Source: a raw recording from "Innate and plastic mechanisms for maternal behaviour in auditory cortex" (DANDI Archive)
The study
The authors image calcium in excitatory or inhibitory neurons of the auditory cortex of female mice while playing tones, recorded pup distress calls and tempo-morphed calls. They ask how much of the cortex's sensitivity to pup calls is innate, and how pup experience and oxytocin shape it.

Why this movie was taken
It is one of many recordings made across animals and stages of experience. This is a pup-naive virgin female (C57BL/6) at baseline; later she was co-housed with a mother and litter, with slow call morphs played. In vivo two-photon imaging, one grey panel; a calcium indicator (type not recorded) in excitatory neurons brightens as calcium rises with firing. Prototypical calls (most common interval between syllables) and non-prototypical calls were played; the session name suggests j8a (prototypical) and j1a, j3a (non-prototypical). Sound times are not stored, so no change can be tied to a call. Raw rate 3.9 frames/s; the clip is 59.14 s (232 frames, about 0.26 s apart) from the middle of 1,220 raw frames. Running mean of 3 frames (0.8 s), light smoothing, fixed contrast, gamma 0.7; no motion or bleaching correction. Scale and orientation unknown. The excerpt was not chosen for its content and may be uneventful.

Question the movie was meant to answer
Which excitatory neurons, if any, change in brightness during pup-call playback before co-housing, when, and for how long?

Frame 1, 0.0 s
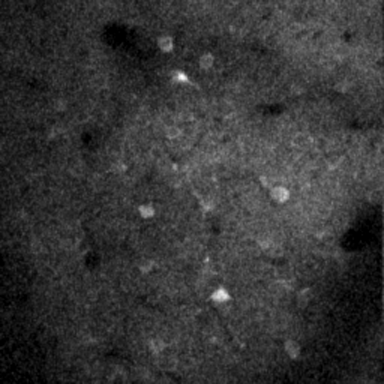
This is a patch of auditory cortex in an awake or anaesthetised (not stated) pup-naive female, where excitatory neurons carry a calcium indicator. When such a neuron fires, voltage-gated channels admit calcium and the indicator brightens within a fraction of a second, then fades over roughly a second as pumps and buffers clear the calcium. In other auditory cortex recordings, calls typically drive sparse, variable subsets of these cells, shaped by local inhibition. The experiment asks which cells already respond to pup calls, prototypical or not, before maternal experience.

At this moment only a handful of cell bodies stand out from a diffuse neuropil of labelled dendrites and axons. One bright soma is triangular with processes leaving its corners, as expected of a pyramidal cell; another bright, compact body trails a thin process. A few dimmer cells are ring-like, their nuclei apparently excluding indicator, whereas the rounder, evenly filled cells may hold indicator in the nucleus, often a sign of heavy expression. Dark gaps are probably blood vessels, whose plasma and red cells carry no indicator and which can shadow tissue beneath. One frame cannot separate firing from high resting expression, so these bright cells are a baseline, not yet responders.

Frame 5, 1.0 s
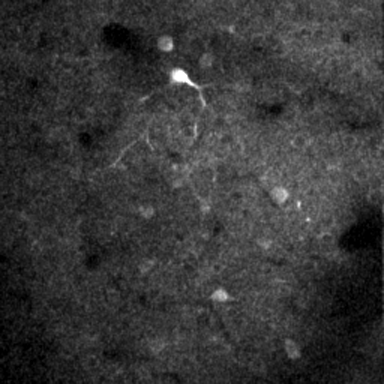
The compact neuron beside the elongated upper vessel probably fires a strong burst. Its soma, already bright, climbs from about 0.3 s until it saturates the display by 0.8 s, while its stout process and a fork emerge almost together with it. Separate thin segments farther away also light up; some may be its own dendrites dipping in and out of the optical section. A spike burst would do this, since back-propagating spikes open calcium channels along dendrites, and the 0.8 s averaging softens the onset.

Other cells change independently. The triangular pyramidal cell and a smaller soma beyond it dim smoothly from the first frame, as if clearing calcium from activity before the clip, whereas a rounder neighbour beside the vessel and two puncta beside the round neuron brighten. The tissue barely moves sideways and the round neuron stays steady, so no large shift is evident, though a small axial one could expose fine processes. The neuropil across the field brightens by a few per cent near 0.8 s, so some shared input is possible. A decay while the same dendrites and neighbours stay in focus would support firing.

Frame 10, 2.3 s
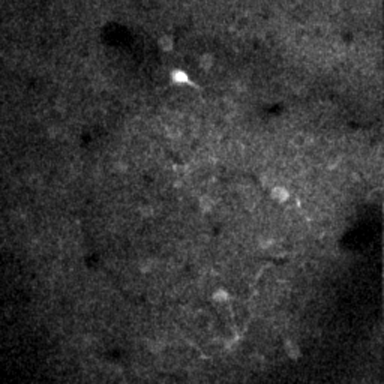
The compact neuron is probably clearing calcium after its burst, with its dendrites ahead of its soma. The distant thin segments fade by about 1.5 s and the forked process shortens toward the cell body by 2.3 s, while the soma stays saturated though its glare shrinks. Thin dendrites have much membrane per unit volume, so pumps empty them faster than a large soma. This strengthens the case for firing, and the nearby vessels and ring-like cells hold their positions. Axial drift is not excluded, because the round neighbour beside it dims too and the puncta by another round neuron fade and return.

From about 1.8 s, a second branched arbor emerges below the triangular pyramidal cell, gaining a long oblique arm by 2.3 s. That soma does not brighten but dims slightly and loses its side processes, so the arbor may belong to an active neuron outside the plane, or have drifted into focus.

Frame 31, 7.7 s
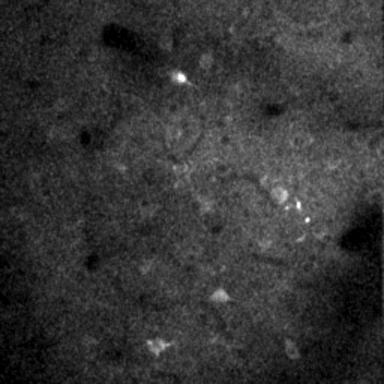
A new, irregular multipolar cell probably fires at the end of this interval. Near the lower pyramidal cell, a barely visible patch becomes a bright soma with stubby processes between 6.7 and 7.7 s. The nearby triangular and ring-like cells hold their shape, so calcium entry explains this better than a focus shift.

In the same second, a row of spots beside the round neuron lights up well above its earlier flashes. They recur at the same places and the round soma does not brighten, so they are probably one dendrite or axon of another neuron, weaving through the optical section. Shared input could drive both events, but one coincidence cannot show that. Two other thin segments, between the round neuron and the large vessel near it, flash together at 3.3 s and are gone within about a second.

The second arbor loses its branches by about 3.3 s and leaves a hazy body that fades to the neuropil by about 7 s, in keeping with a transient in a neuron just out of plane. The compact neuron does not simply decay: it dims to about 6.1 s, then brightens again to 6.9 s, probably with further spikes before its calcium has cleared.

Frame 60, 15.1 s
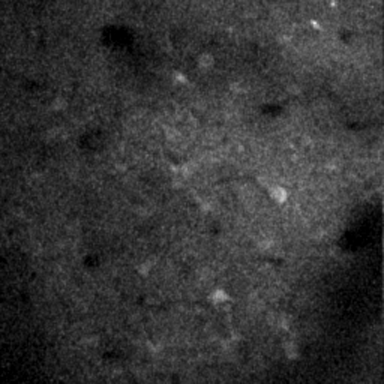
The neurons that fired earlier clear their calcium, and one thin process is active twice more. The irregular multipolar cell peaks near 8.2 s, fades by about 10 s and merges almost into the neuropil by 11.3 s, as expected after a brief burst. The compact neuron dims from its second rise to a faint core by 12 s, when the round neuron and nearby vessels look much as they did at 7.7 s. Its lingering brightness was therefore mostly calcium, from repeated firing and slow clearance, rather than strong resting expression.

The spots beside the round neuron peak near 7.9 s, dip, brighten again at 10.0 s, decay by 11.3 s, flash together at 12.5 s and fade by 13.5 s. The round soma stays nearly steady, which supports one repeatedly active process from another cell. The triangular neuron rises slightly with the first two flashes but not clearly with the third, so any link between them is loose.

At 15.1 s, two aligned puncta light up in the opposite neuropil, probably another active dendrite or axon. The triangular and ring-like cells also lose definition as the tissue begins to slide sideways.

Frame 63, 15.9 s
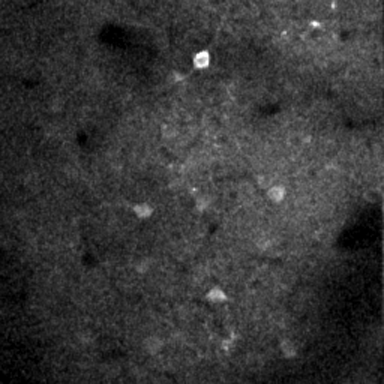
A ring-like neuron probably fires a strong burst, the clearest candidate response since the compact neuron's. Its soma was already faintly in focus at 15.1 s, then climbs over about 0.5 s until its rim saturates at 15.9 s. Its centre stays darker, so the indicator is mainly cytoplasmic and the nucleus excludes it. A thin process toward the neighbouring compact neuron appears as the cell brightens, as expected if calcium also enters its dendrite. The compact neuron does not brighten, so the process alone is no evidence of a synapse between them.

The tissue also slides sideways, by about a sixth of the round neuron's width, with some change of depth likely: a vessel gap shrinks, and the triangular cell sharpens while the round neuron becomes more ring-like. This movement could help reveal two returning structures: the small soma between the vessels that was bright when the clip began, and the branched arbor below the triangular cell last seen near 2.3 s. Their firing is therefore less certain. The aligned puncta weaken slightly by 15.9 s as a third joins them, consistent with activity in one or more processes.

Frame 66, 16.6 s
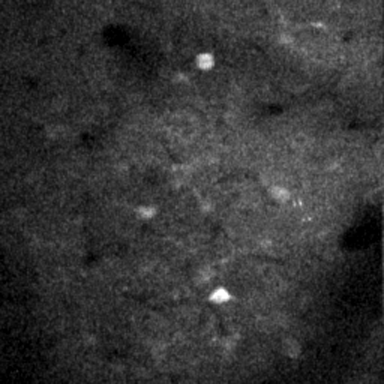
The triangular pyramidal neuron probably fires now, as the ring-like neuron's burst ends. Its soma brightens from 16.1 s and its core saturates by 16.4 s, staying so at 16.6 s. Most other somata dim or blur, so a general brightness rise cannot explain this, and a pure focus change would have to favour this one cell. Calcium entry during spiking is likelier. A faint soma and process immediately above it brighten over the same half second; that neighbour may fire weakly too, or a change of depth may bring it in.

The ring-like neuron stays bright until about 16.1 s, then its rim and thin process fade, consistent with calcium clearance. Its centre fills in probably because averaging blends frames as the brain slides sideways, fastest near 16.4–16.6 s, not because calcium enters the nucleus.

The spots beside the round neuron return without that soma brightening, again suggesting another cell's process; their doubling probably comes from the same blending. The opposite puncta and lower branched segments fade or blur, through calcium decay, movement or both.

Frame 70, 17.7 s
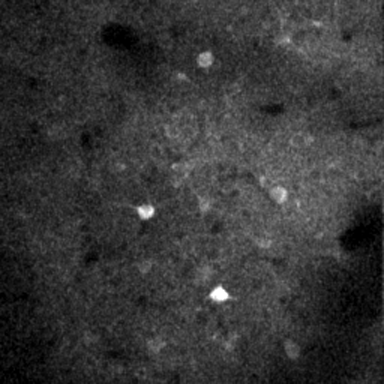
The small soma between the ring-like and triangular cells probably fires a burst now, becoming the third active neuron of this group. This is the cell that reappeared near 15.6 s during the movement; it held a middling brightness to 16.6 s, then brightens by 16.9 s and is near saturation by about 17.4 s. A thin process lights up with it, reaches farthest around 17.2 s and shortens by 17.7 s, as expected if calcium enters the dendrite during spiking and clears there first.

The tissue settles as well: vessel edges and faint rings sharpen, so refocusing may add to the rise. The round neuron sharpens without a comparable rise, which favours firing.

The triangular neuron stays saturated, through continued spiking or slow clearance. The ring-like neuron dims and regains its darker centre, and the doubled spots merge before fading, supporting the earlier blending explanation.

Three neurons have thus brightened within about two seconds, the small soma in two steps. Shared input, perhaps sound or arousal, could group them, but so could chance, with movement exaggerating the cluster.

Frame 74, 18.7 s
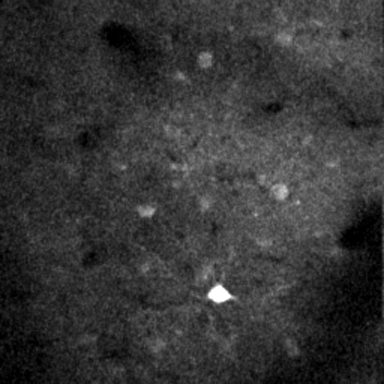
The triangular pyramidal neuron probably keeps firing, while the compact soma that fired just before it clears its calcium. The triangular soma's saturated area widens steadily from about 18 s through 18.7 s and the process at its corner thickens, with faint strands appearing around the cell from about 18.4 s. Slow clearance alone would shrink that glare, so of the two options I left open at 17.7 s, continued spiking now fits better. Saturation hides how far calcium still climbs.

That small soma loses its thin process by about 18.2 s, then fades to a dim, cup-like body, much as the first compact neuron's dendrites emptied before its soma. Its changed outline, the fading rings and a lengthening vessel gap suggest a small axial shift that may exaggerate the decline. The earlier ring-like neuron keeps clearing calcium, losing about half of its remaining rise.

One punctum near the round neuron appears by 18.2 s and weakens by 18.7 s, either brief activity in a thin process or a passing change of focus. The grouped neurons thus began close together but do not share one duration, so any common input did not set their length of firing.

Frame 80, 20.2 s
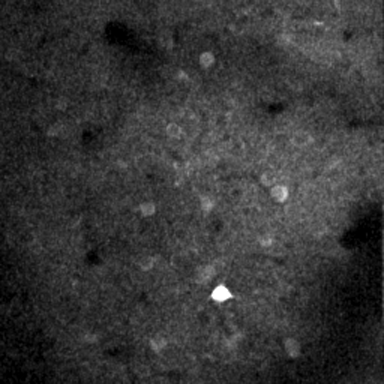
The triangular pyramidal neuron probably slows or stops firing, as calcium begins to clear from its dendrites first. Faint strands still radiate from it at 18.9 s, which suggests they are its own dendrites, then mostly vanish by 19.5 s. The process at its corner shortens to a stub by 19.7 s. The soma stays saturated but its glare narrows slightly, reversing the earlier widening, so weak continued spiking remains possible.

The compact soma between it and the ring-like cell keeps dimming even as its cup-like shape fills out into a rounder body. Losing focus alone would not readily give that fuller outline, so calcium clearance probably accounts for much of the decline.

The plane also shifts slightly: faint ring-like cells sharpen and the round neuron's rim becomes clearer, so these cells need not be firing, and some dendrites may have left the plane. A short segment beyond the ring-like neuron brightens from about 19.5 s and persists. It lies where one of the aligned puncta flashed at 15.1 s, so it is probably the same process, active again or brought back into focus.

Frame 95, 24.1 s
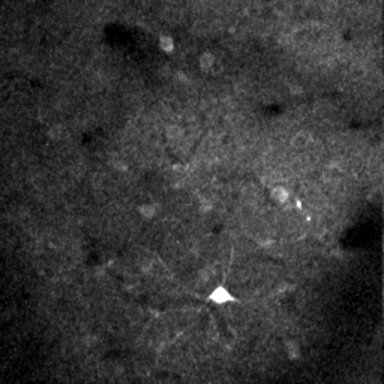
The triangular pyramidal neuron probably fires a second burst after several seconds of calcium clearance. Its saturated soma widens slightly near 21.0 s, then narrows to 23.6 s. By 24.1 s it widens abruptly, and thin processes appear on several sides, including one long process from its apex. Calcium entry with back-propagating spikes would light soma and dendrites together like this, and it strengthens the reading that the earlier radiating strands were its own dendrites.

The small soma between it and the ring-like cell brightens again near 22.8 s with a thin process, probably a weaker second burst. At 24.1 s the spots beside the round neuron are bright again while that soma stays nearly steady, and the rounder neuron beside the elongated upper vessel rises sharply, probably firing too.

Near 21.0 s the neuropil around the round neuron brightens by several per cent, and the two thin segments that flashed at 3.3 s flash again, with a longer process reaching toward the large vessel there. Brief shared input could do this, as could passing focus. The near-coincidence at 24.1 s could likewise reflect shared input, chance or movement.

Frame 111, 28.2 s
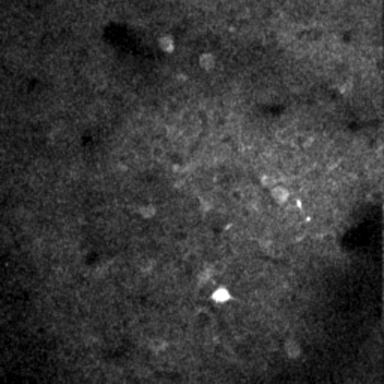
A neuron immediately above the triangular pyramidal cell probably fires a brief burst. Its soma, faint at 24.8 s, brightens together with a long oblique process and a shorter one on the opposite side by 25.3 s, and peaks near 25.6 s, as expected if spikes bring calcium into its dendrites. By 26.1 s the long process has shortened toward the cell body, and by 26.9 s both are nearly gone while the soma fades more slowly to 28.2 s, again the dendrites-first clearance. Nearby cells hold their positions, though a small axial shift may have helped reveal the processes.

The rounder neuron beside the elongated upper vessel peaks at 24.6 s, then dims over about two and a half seconds before a smaller second rise near 27.9 s. This course looks like two bursts rather than passing focus.

The triangular neuron's second burst ends: most of its dendrites are lost by 24.8 s and its saturated soma shrinks, apart from a brief widening near 27.4 s that could be a few more spikes.

The spots beside the round neuron stay active to 25.3 s, vanish by 26.9 s and return together by 28.2 s without that soma brightening, further support for one repeatedly active process. A small body touching the round neuron also brightens by 28.2 s, through activity or focus.

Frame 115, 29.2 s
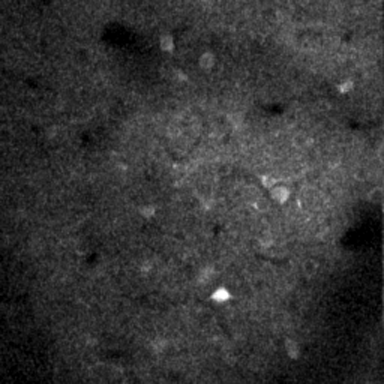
A local group of neurons and processes around the round neuron probably becomes active together, briefly. The small cell touching it, a soma between the upper vessel gaps and a spot on the round neuron's other side all rise from 28.2 s or just before and peak near 28.7 s. A faint beaded process runs from the small cell past the round neuron, other thin segments appear nearby, and the surrounding neuropil brightens by several per cent. By 29.2 s the neuropil is nearly back to its earlier level and the upper soma has lost about two fifths of its rise. The round neuron holds nearly steady, so touching cells need not fire together.

Shared afferent input, perhaps sound, would recruit cells, processes and neuropil like this. A ring-like cell sharpens and a vague soma appears nearby, however, so a brief axial shift that exposes several structures at once is not excluded.

The recurring process beside the round neuron decays again, its far spot almost gone by 28.9 s while the near one shrinks more slowly, through uneven calcium clearance or a slight tilt out of the plane. The triangular neuron stays saturated but continues to narrow, as expected of slow clearance.

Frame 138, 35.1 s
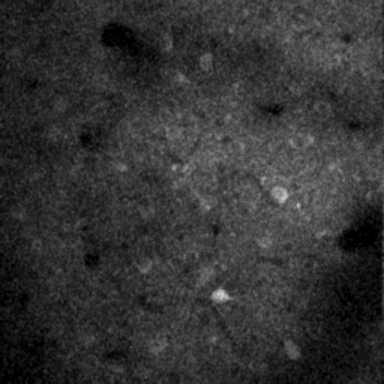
The triangular pyramidal neuron probably clears most of the calcium from its second burst. Its soma loses its saturated glare between 29.2 and 31.2 s and dims further by 33.0 s. A small rise at 34.1 s, with the corner process reappearing, suggests a few more spikes or a focus shift.

The process beside the round neuron is active twice more. Its spots brighten together near 30.0 s, fade by 33.0 s, flash strongest at 34.1 s and nearly vanish by 35.1 s. The round soma stays steady, so another cell again fits best, and the process empties far faster than the pyramidal soma.

The neuron above the triangular cell brightens modestly at 33.0 s with a thin process, then fades, perhaps a weaker repeat of its 25.3 s burst. Just before, at 32.5 s, a small body next to the pale elongated soma beyond the triangular cell flashes for about a second, a further candidate event. The small touching cell fades by 30.2 s, completing its brief event. The soma between the upper vessels also dims quickly, so focus may have contributed to that candidate.

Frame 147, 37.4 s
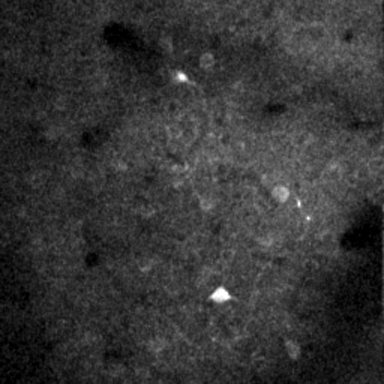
The compact neuron beside the elongated upper vessel, the one that burst in the first second, probably fires again after more than twenty quiet seconds. Its soma is faint until about 36.4 s, then brightens abruptly by 36.6 s as a thin process lights up. The process reaches farthest near 36.9 s and retracts to a stub by 37.4 s while the soma stays bright, again the dendrites-first clearance. The vessel and neighbouring somata barely change during the rise, which favours calcium entry over refocusing.

The triangular pyramidal neuron probably resumes firing in two steps: its soma brightens by 36.4 s, eases slightly, then saturates by 37.4 s with its corner processes clearer.

The process beside the round neuron goes dark by 35.8 s and flashes at two spots by 37.4 s, the round soma staying steady. It also flashed as the triangular neuron rose at 24.1 and 34.1 s, but its other flashes without that neuron suggest shared input or movement rather than one cell. A small axial shift at 37.4 s, when an upper soma turns ring-like, could contribute.

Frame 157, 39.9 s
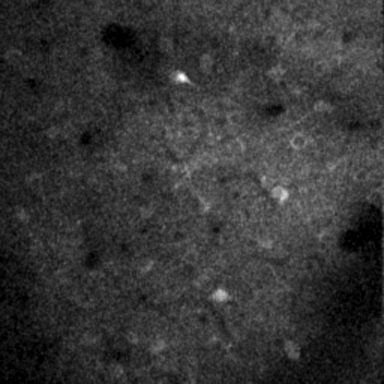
The triangular pyramidal neuron probably ends its renewed firing and clears calcium, while the compact neuron beside the elongated vessel fires again. The triangular soma stays saturated to about 38.1 s, then dims and loses its corner processes by 39.9 s, much faster than after its second burst. A shorter burst could explain this. A dark, narrow gap beneath it, probably a capillary, comes into view from about 38.7 s, so the plane may have moved; but the same gap was visible near 36.4 s while the soma was bright, so a shift alone does not account for the loss.

The compact neuron dims by 38.7 s, then recovers with its process by 39.2–39.4 s and stays bright, consistent with a second burst before calcium had cleared, though refocusing could add to it.

The process beside the round neuron dims from 38.7 s, its far spot first, and is dark by 39.9 s. A sharp ring-like cell and two vague somata then appear together, more likely brought into focus than all firing; the brighter edge on the round neuron is equally uncertain.

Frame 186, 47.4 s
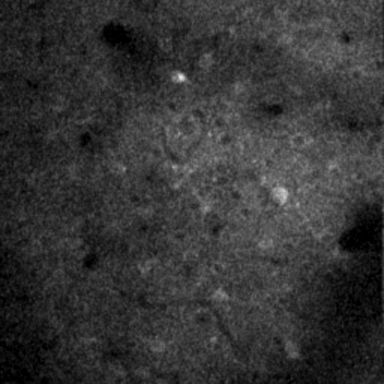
The compact neuron beside the elongated upper vessel probably fires at least two more bursts, then clears its calcium. Its soma dims by 41.0 s, saturates with its process by about 42 s, eases near 43.5 s, and brightens again with a longer process by 44.5 s. The process shortens by 46.1 s and is almost gone by 47.4 s, when the soma is much dimmer, so firing in bouts fits better than one slow transient.

The triangular pyramidal neuron falls almost to neuropil brightness, apart from a slight rise near 43.5–44.0 s. Its earlier glare was therefore mostly calcium, although the capillary beneath it lengthens, so axial shift may exaggerate the loss.

Near 43.3 s several scattered somata, one of them with a long oblique process, rise together from neuropil level and fade within about a second and a half. They lie far apart, so either a brief shared input recruits them or a passing change of depth exposes them at once.

The process beside the round neuron is active from about 44 to 46 s, then dark. A segment now reaches that soma's edge, but the soma stays steady, so another cell's process passing close remains likelier.

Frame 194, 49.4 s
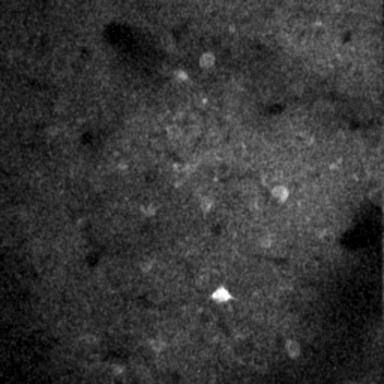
The triangular pyramidal neuron probably fires its strongest-onset burst so far, from near-resting calcium. Its soma, barely above neuropil at 47.4 s, brightens by 47.6 s and saturates by 48.1 s, with the averaging smearing what may be a faster rise. The capillary beneath it and the round neuron barely change during the first rise, so calcium entry fits far better than refocusing. A faint oblique strand beside the cell at 48.1 s is mostly lost by 48.6 s, possibly a dendrite clearing first. The soma stays saturated through 49.4 s with its corner process intact, through continued spiking or slow clearance.

The process beside the round neuron shows no flash comparable with its earlier ones, which weakens any fixed link with this cell. The compact neuron beside the upper vessel keeps clearing calcium.

By 49.2 s the ring-like cell near it and another in the lower tissue sharpen, a cup-like soma appears and the capillary fades: a small axial shift, more likely than joint firing.

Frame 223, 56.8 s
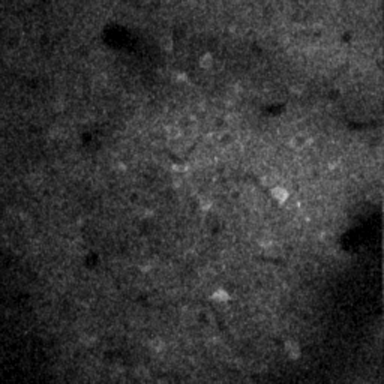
The triangular pyramidal neuron probably adds spikes to its burst, then clears its calcium. Its soma narrows by 50.7 s, widens again by 51.7–52.0 s, then dims steadily, leaving an unsaturated body by 56.8 s. The renewed widening argues against uninterrupted clearance from 49.4 s, though the tissue shifts slightly just then, and capillaries appearing near it and the round neuron suggest some change of depth.

A ring-like neuron below the elongated vessel probably fires briefly. Only a faint ring at 49.4 s, it has a bright rim, a darker centre and a thin process at 50.7 s, and is nearly back to a faint ring by 52.0 s. Nearby somata do not brighten with it, favouring calcium entry.

Beside the steady round neuron, the two familiar spots flash together near 50.0 s. A short segment close to them then lights at about 51.7 and 55.3 s, with only one spot at 54.0 s and both again, faintly, at 56.8 s. The spots and the segment thus take turns, which suggests at least two processes, so my earlier single-process account may be too simple; small focus changes could also expose them in turn.

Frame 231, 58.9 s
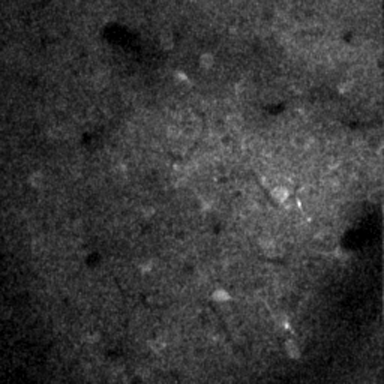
A thin process and the small bright body it runs from probably become active at the end of this interval, beyond the triangular pyramidal neuron. The body is barely visible at 58.1 s, then brightens by 58.6 s together with a faint oblique process, while the pale elongated soma beside it stays dim. It flashed at the same place at 32.5 s, so it is probably a recurrently active structure: a small soma, or a thick dendrite of a cell outside the plane. The capillary beside the round neuron sharpens at the same time, so an axial shift may help reveal it.

The spots beside the round neuron peak near 57.6 s, fade by 58.1 s and brighten again by 58.9 s, when a thin strand joins them. These two spots therefore probably belong to one process, though the alternating segments seen earlier may still include another.

The compact neuron beside the elongated vessel brightens modestly near 57.9–58.1 s with a short process and then dims, consistent with a weak burst. The triangular neuron has stopped dimming: it levels off near 58 s and rises very slightly by 58.9 s, too little to call firing.

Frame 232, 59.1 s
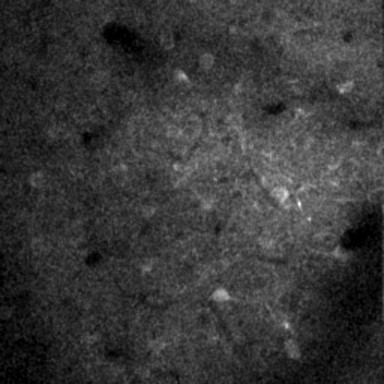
Several structures around the round neuron probably become active together, or come into focus together, as the clip ends; a quarter of a second is little to judge by. A soma near the upper vessels brightens steeply, thin segments appear in the neuropil, and the neuropil itself is about a tenth brighter than a second earlier. The same soma, with local neuropil, rose at 28.7 s, so this may be a second response of one local group to shared input; a return to the same depth would look alike. Meanwhile the strand joining the two spots is lost and the small body beyond the triangular cell dims, perhaps beginning to clear calcium.

Over the minute, then, a few excitatory neurons in this pup-naive cortex probably fired in separate bouts. Most stayed bright for one to several seconds, whereas the triangular neuron and the compact neuron beside the elongated vessel fired repeatedly, the latter in the first seconds and again from 36.6 s. The round neuron stayed nearly steady. Without sound times, these are candidates for call responses, and spontaneous activity explains them equally well.

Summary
Excitatory neurons in this pup-naive auditory cortex probably fire in sparse, separate bouts. Spikes admit calcium, the indicator brightens soma and dendrites, and thin dendrites usually clear before the soma, as reported with GCaMP6s in visual cortex (PMC6974354). One compact neuron beside the elongated upper vessel, already bright at 0.0 s, bursts from about 0.3 s, rises again at 6.9 s, fades by 12 s and is quiet until 36.6 s; it then fires repeatedly to about 45 s and weakly near 58 s. An irregular multipolar cell peaks near 8.2 s. A ring-like neuron (15.9 s), the triangular pyramidal neuron (from 16.1 s) and a small soma between them (17.4 s) brighten within about two seconds. The triangular neuron brightens again at 24.1 s, when radiating dendrites appear, then at 36.4–38.1 s and 47.6–52 s; it is dim by 59.1 s. A rounder neuron beside the elongated vessel peaks at 24.6 s, and the cell above the triangular one near 25.6 s. A local group around the steady round neuron, with its neuropil, brightens at 28.7 s, and part of it again at 59 s. Small movements of the tissue make fainter events uncertain.

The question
The movie answers this partly. Several excitatory neurons change brightness before co-housing, but nothing shows that calls caused it. The ring-like neuron is clearest at 15.9 s, saturated there but dim at 0.0 and 24.1 s, and stays bright for about a second. The triangular neuron is saturated at 24.1 s and much dimmer at 39.9 and 59.1 s; its bouts last from about two to more than seven seconds, including slow calcium clearance. The compact neuron is active in two separate periods, about 0–9 s and 37–47 s, and dim at 24.1 s. Without sound times, call responses, spontaneous firing and arousal cannot be separated, nor can prototypical calls be compared with non-prototypical ones.

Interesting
1. Three neurons brighten between 15.4 and 17.7 s, while the tissue makes its largest sideways movement of the clip. Arousal or body movement could recruit them, or a change of depth could exaggerate the cluster. Confidence is low. Registering the full recording, with body or pupil video and a calcium-independent second channel, would test this.

2. At 28.7 and again at 59 s, the same soma near the upper vessels and the neuropil around the round neuron brighten together, by about a tenth in the neuropil, without the sideways jump seen at 15–17 s. Shared afferent input, perhaps sound, would do this, but so would revisiting one depth. Confidence is low, and the second event is cut off. Aligning the whole recording to sound times would decide it.

3. The spots beside the round neuron flash many times while that soma stays steady, so another cell's dendrite or axon probably passes close by. They tend weakly to rise with the triangular neuron (24.1 and 34.1 s), but do not flash during its rise at 47.6 s, and a neighbouring segment alternates with them. I am fairly sure the activity is not the round soma's, but unsure of its source. Volumetric imaging or single-cell filling could trace it.

